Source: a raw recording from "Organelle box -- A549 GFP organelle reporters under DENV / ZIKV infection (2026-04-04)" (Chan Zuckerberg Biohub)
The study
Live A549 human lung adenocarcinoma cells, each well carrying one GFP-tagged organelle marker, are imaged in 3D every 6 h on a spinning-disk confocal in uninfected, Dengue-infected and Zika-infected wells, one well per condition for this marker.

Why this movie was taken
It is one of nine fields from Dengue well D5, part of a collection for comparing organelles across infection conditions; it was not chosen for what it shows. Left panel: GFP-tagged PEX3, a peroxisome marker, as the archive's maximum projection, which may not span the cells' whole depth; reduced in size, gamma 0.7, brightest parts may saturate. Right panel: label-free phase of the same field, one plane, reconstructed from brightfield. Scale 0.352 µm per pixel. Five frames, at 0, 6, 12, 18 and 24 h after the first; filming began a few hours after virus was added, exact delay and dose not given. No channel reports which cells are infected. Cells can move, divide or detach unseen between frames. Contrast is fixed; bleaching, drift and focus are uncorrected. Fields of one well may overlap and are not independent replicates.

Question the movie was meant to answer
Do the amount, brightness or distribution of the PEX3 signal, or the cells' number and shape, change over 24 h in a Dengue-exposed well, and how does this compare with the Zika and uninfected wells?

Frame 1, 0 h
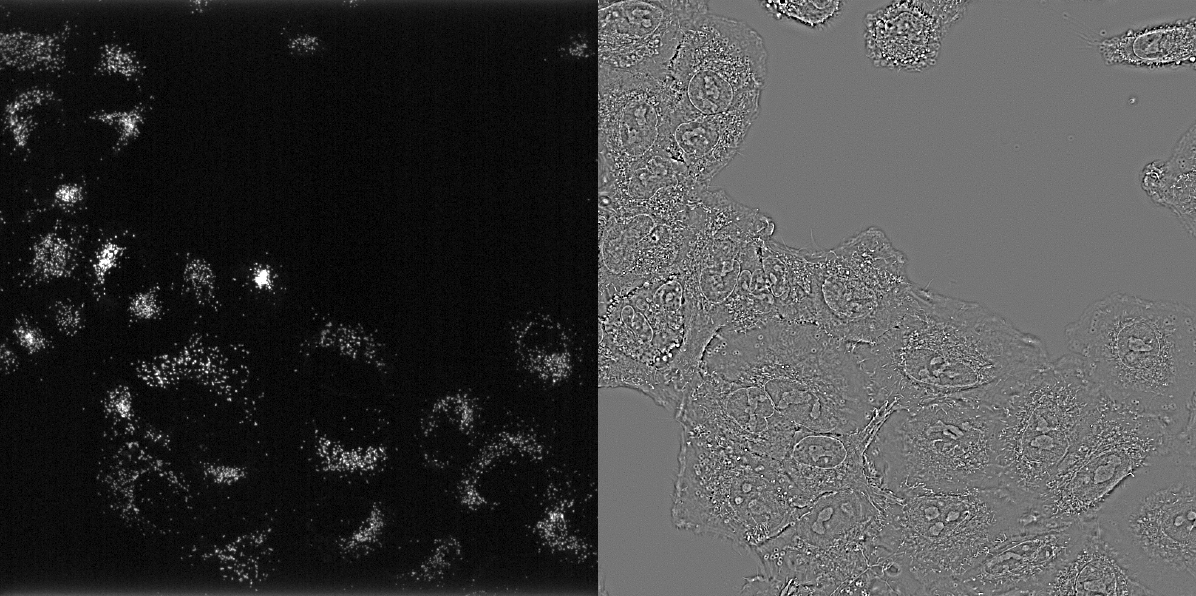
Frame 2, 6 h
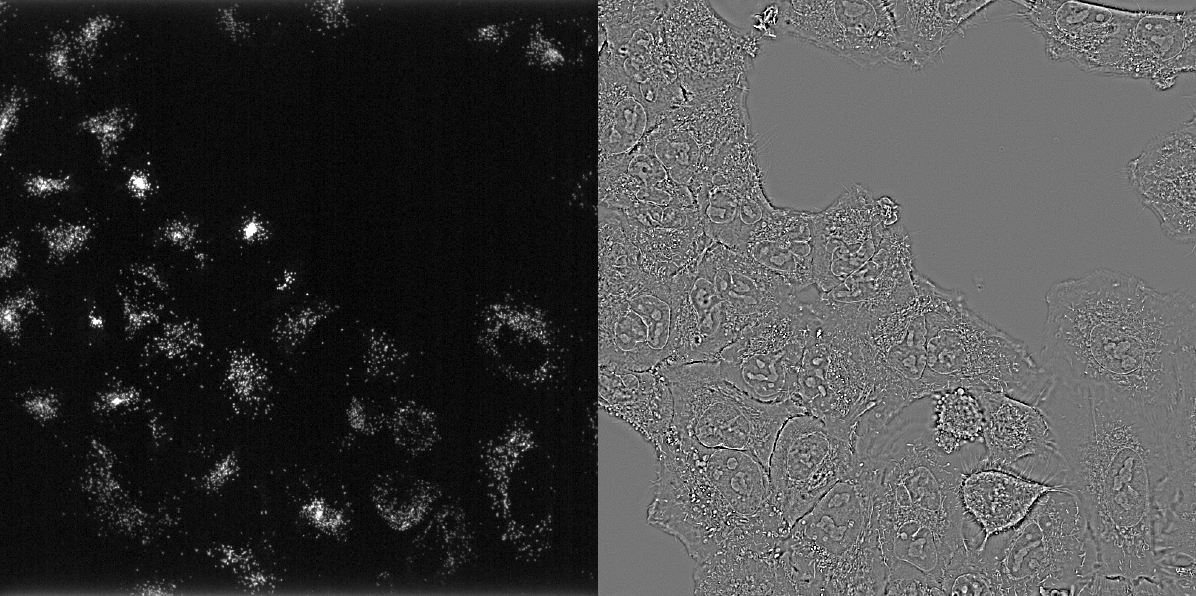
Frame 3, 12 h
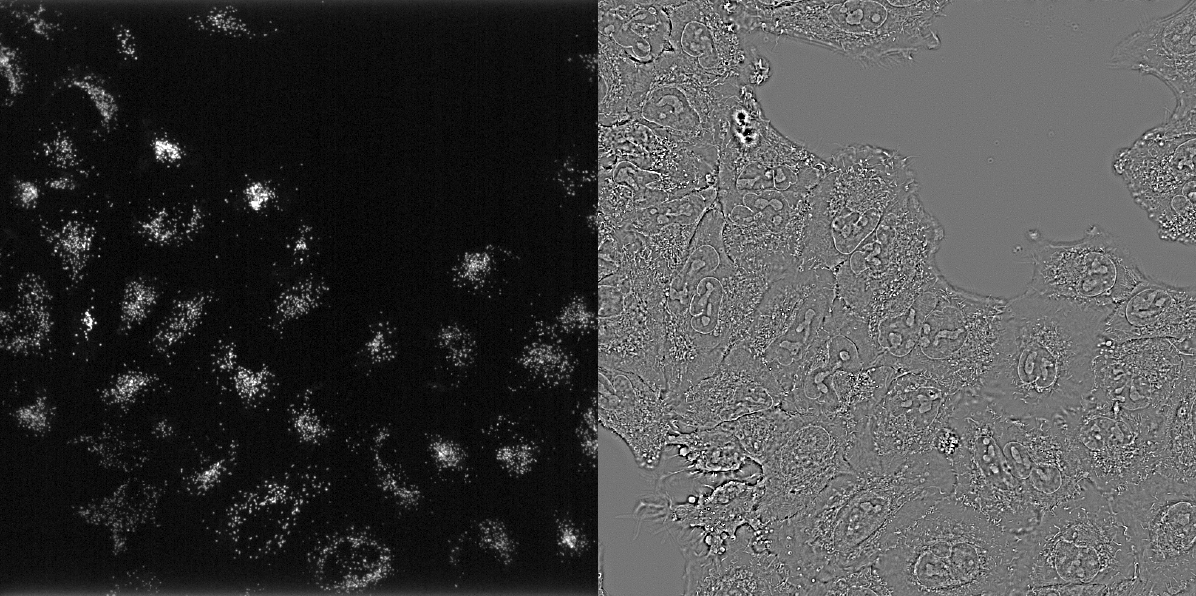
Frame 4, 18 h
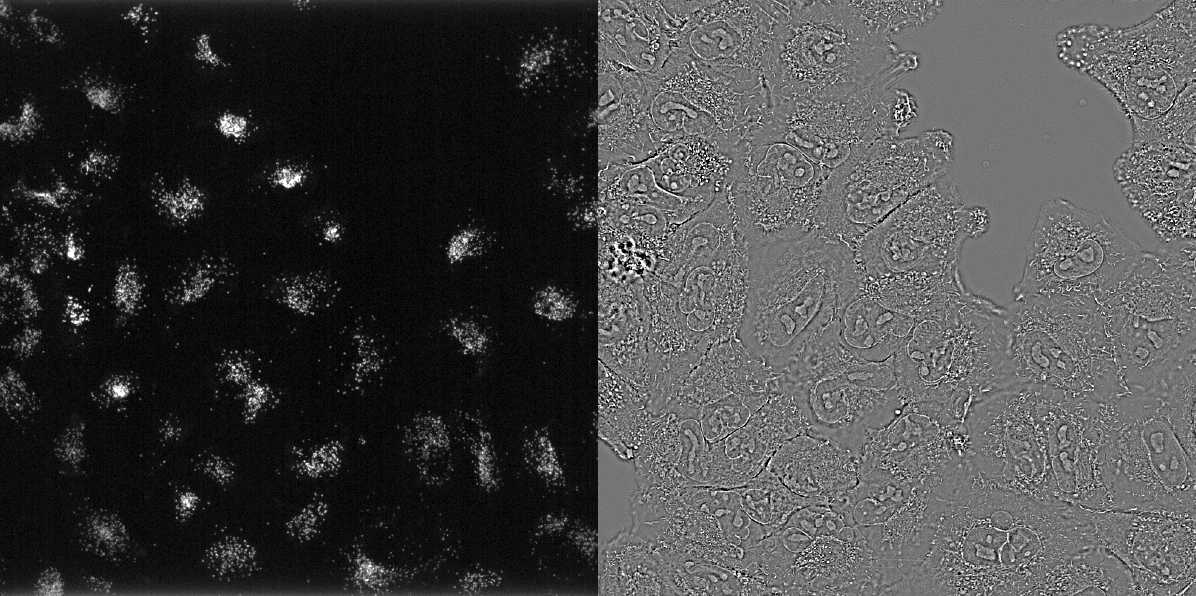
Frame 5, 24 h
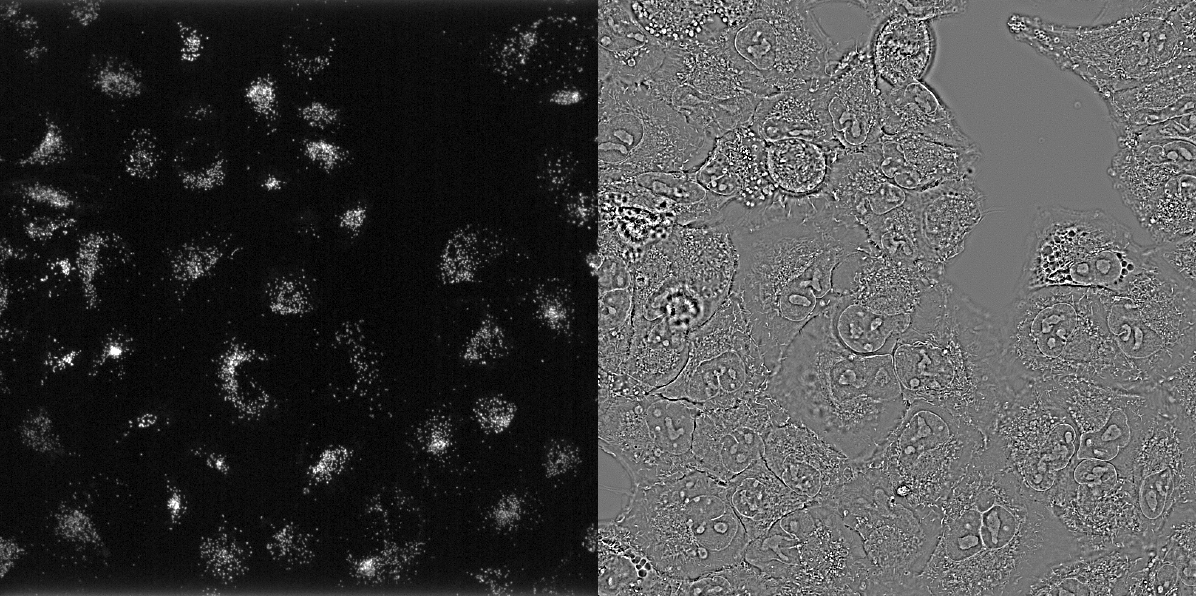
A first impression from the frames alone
One cell fills with coarse vesicles within 6 h while its peroxisome cluster spreads but keeps its PEX3. Seen: at 18 h this place holds a flat cell with a compact, bright PEX3 cluster. At 24 h a cell there is crowded with coarse round vesicles around two round bodies (nucleoli or nuclei), and its puncta form a broad arc. Earlier measurement: the cluster's typical radius rose from about 4 to 6 µm with little loss of total signal, so this is redistribution and not peroxisome loss. Inference: vacuoles may push peroxisomes outward, or one stress or infection response may cause both. It is the most distinct single-cell organelle change in the field, and a second vacuolated cell lies at the lower left corner. No infection marker exists and identity across 6 h is only probable.

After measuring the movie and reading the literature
A cell vacuolates and its peroxisomes spread out
In a Dengue-exposed well one lung cancer cell filled with watery-looking bubbles within six hours while its peroxisomes spread apart and mostly remained, but 4 of 52 peroxisome clusters in the uninfected well spread about as much and the only other bubbled cell measured did not spread its peroxisomes, so a link between the two is not shown.

The tests that would decide cause (viral antigen, a vacuole-membrane label, the 3D stack, faster frames) cannot be run on this material, and the available test of displacement came out negative. What follows concerns one cell.

That cell lies flat at the gap's edge, finely granular at 12 and 18 h, and at 24 h is packed with round bodies up to about 2.9 µm across. They are darker than cytoplasm where nucleoli are brighter, so I infer watery vacuoles rather than lipid droplets. The 'two round bodies' are probably two nucleoli in a nucleus recognisable at 18 h, so this is very probably the same cell.

Its peroxisome cluster widens from a median radius of 3.6 to 5.9 µm. Total PEX3 falls by 7 to 25%, depending on threshold and segmentation, after rising 25% in the previous interval. Large loss is excluded within this display; 'no loss' is not. A maximum projection does not conserve signal, flattening could widen a projected cluster, and a few pixels saturate at 18 h. Projection could not create the phase vacuoles, though a single phase plane might have missed earlier ones.

Spreading of this size is not rare. Ratios of at least 1.55 occur in 17 of 170 matched pairs: 10 of 102 Dengue (the target included, at 1.58), 3 of 16 Zika, 4 of 52 uninfected. A vacuolating Dengue_7 cell barely changed, 3.6 to 3.9 µm, though its vacuoles lie mostly beside the cluster. Puncta are not depleted at 22 vacuole centres (p=0.80), a test that would miss dips under about 40%; three of nine large dark blobs are GFP-poor and six are not. Pushing by vacuoles is unproven.

Coarse vacuoles appear by 24 h in 2 of 3 Dengue fields and the one Zika field, and no heavily vacuolated flat cell appears in 2 uninfected fields, one of which has a cell with small vacuoles. This was unblinded, with one well per condition, and my automatic counter did not separate conditions. It suggests, and does not establish, a virus effect.

Vacuolation is already known: in Zika-infected myoblasts and Dengue-exposed blood phagocytes. Flaviviruses are reported to lower peroxisome number; one cell of unknown infection cannot contradict that. What remains new is small: a two-time-point view of PEX3 as one A549 cell vacuolates. Blind scoring across all wells, with viral antigen and ER or endosome labels, would settle it.

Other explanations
1. Vacuoles push peroxisomes outward, the first reader's suggestion: about 15%. For: three of nine large dark blobs are GFP-poor; radius 5.86 µm exceeds the field's 90th percentile of 5.11 µm, by a similar but not identical method. Against: no depletion at 22 vacuole centres (p=0.80; random-sample SD 0.019 on 0.088, so only a dip of roughly 40% would show), and DENV_7's vacuolated cell did not spread. There the vacuoles lie mostly beside the cluster, so it is a weak counter-example.
2. A different cell moved in: about 5%. For: six-hour gap. Against: matching nucleus, nucleoli, position.
3. Lipid droplets or a depth/projection effect: about 5%. Against: bodies are phase-dark; neighbours in the same plane stay sharp. For: one phase plane may have missed vacuoles at 18 h, and cell flattening could widen a projected cluster.
Separate question, trigger: infection about 50%, uninfected stress or phototoxicity about 50%; nothing here decides.

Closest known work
Nearest opened: PMC7508361 (passages): Zika-infected human myoblasts show paraptosis-like cytoplasmic vacuolization by electron microscopy at 48 h; it cites Monel 2017 (PMC5470047, attempted, not open) for massive vacuolization. Same: flavivirus, vacuoles. Differs: Zika, muscle, no peroxisome result in the passages read.
PMC8121593 (passages): Dengue exposure gives 82.5% vacuolated mononuclear blood cells versus 24% mock at 24 h. Same: Dengue, vacuoles by 24 h. Differs: blood phagocytes, TNF-alpha.
PMC8874546 (passages): flavivirus infection reported to lower peroxisome number; Zika capsid does so in A549. Differs: here no large loss of PEX3 signal, in one cell of unknown infection.
PMC9555206 (abstract only): Zika-induced vacuoles in neural progenitors, blocked by heparin.
PMC9267113 (abstract only): jaspine B vacuolates A549 cells without virus.
PMC10754076 (abstract only): flavivirus gathers ER into perinuclear compartments.
Left as new: only a two-time-point view of PEX3 in one A549 cell as it vacuolates.

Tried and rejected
PEX3 depletion at vacuole centres: not found (p=0.80), with low power and the nucleus as positive control. Panel shifts of up to 4 px revealed no hidden exclusion. Automatic vacuole counting did not separate conditions: clustered counts at 24 h (threshold 80) were Dengue_8 39, Dengue_7 0, Dengue_5 15, Zika_3 24, uninfected_7 0, uninfected_4 13. Hits in uninfected_4 fall on rounded cells, and the zero for Dengue_7 misses visible large vacuoles, so the counter fails its own positive control and its zeros are not evidence. The condition comparison therefore rests on unblinded viewing. In the main movie, left-edge vesicular bodies are out of focus and PEX3 could not be assigned to them; the lower-left vacuolated cell is cut by the frame edge and was not measured.

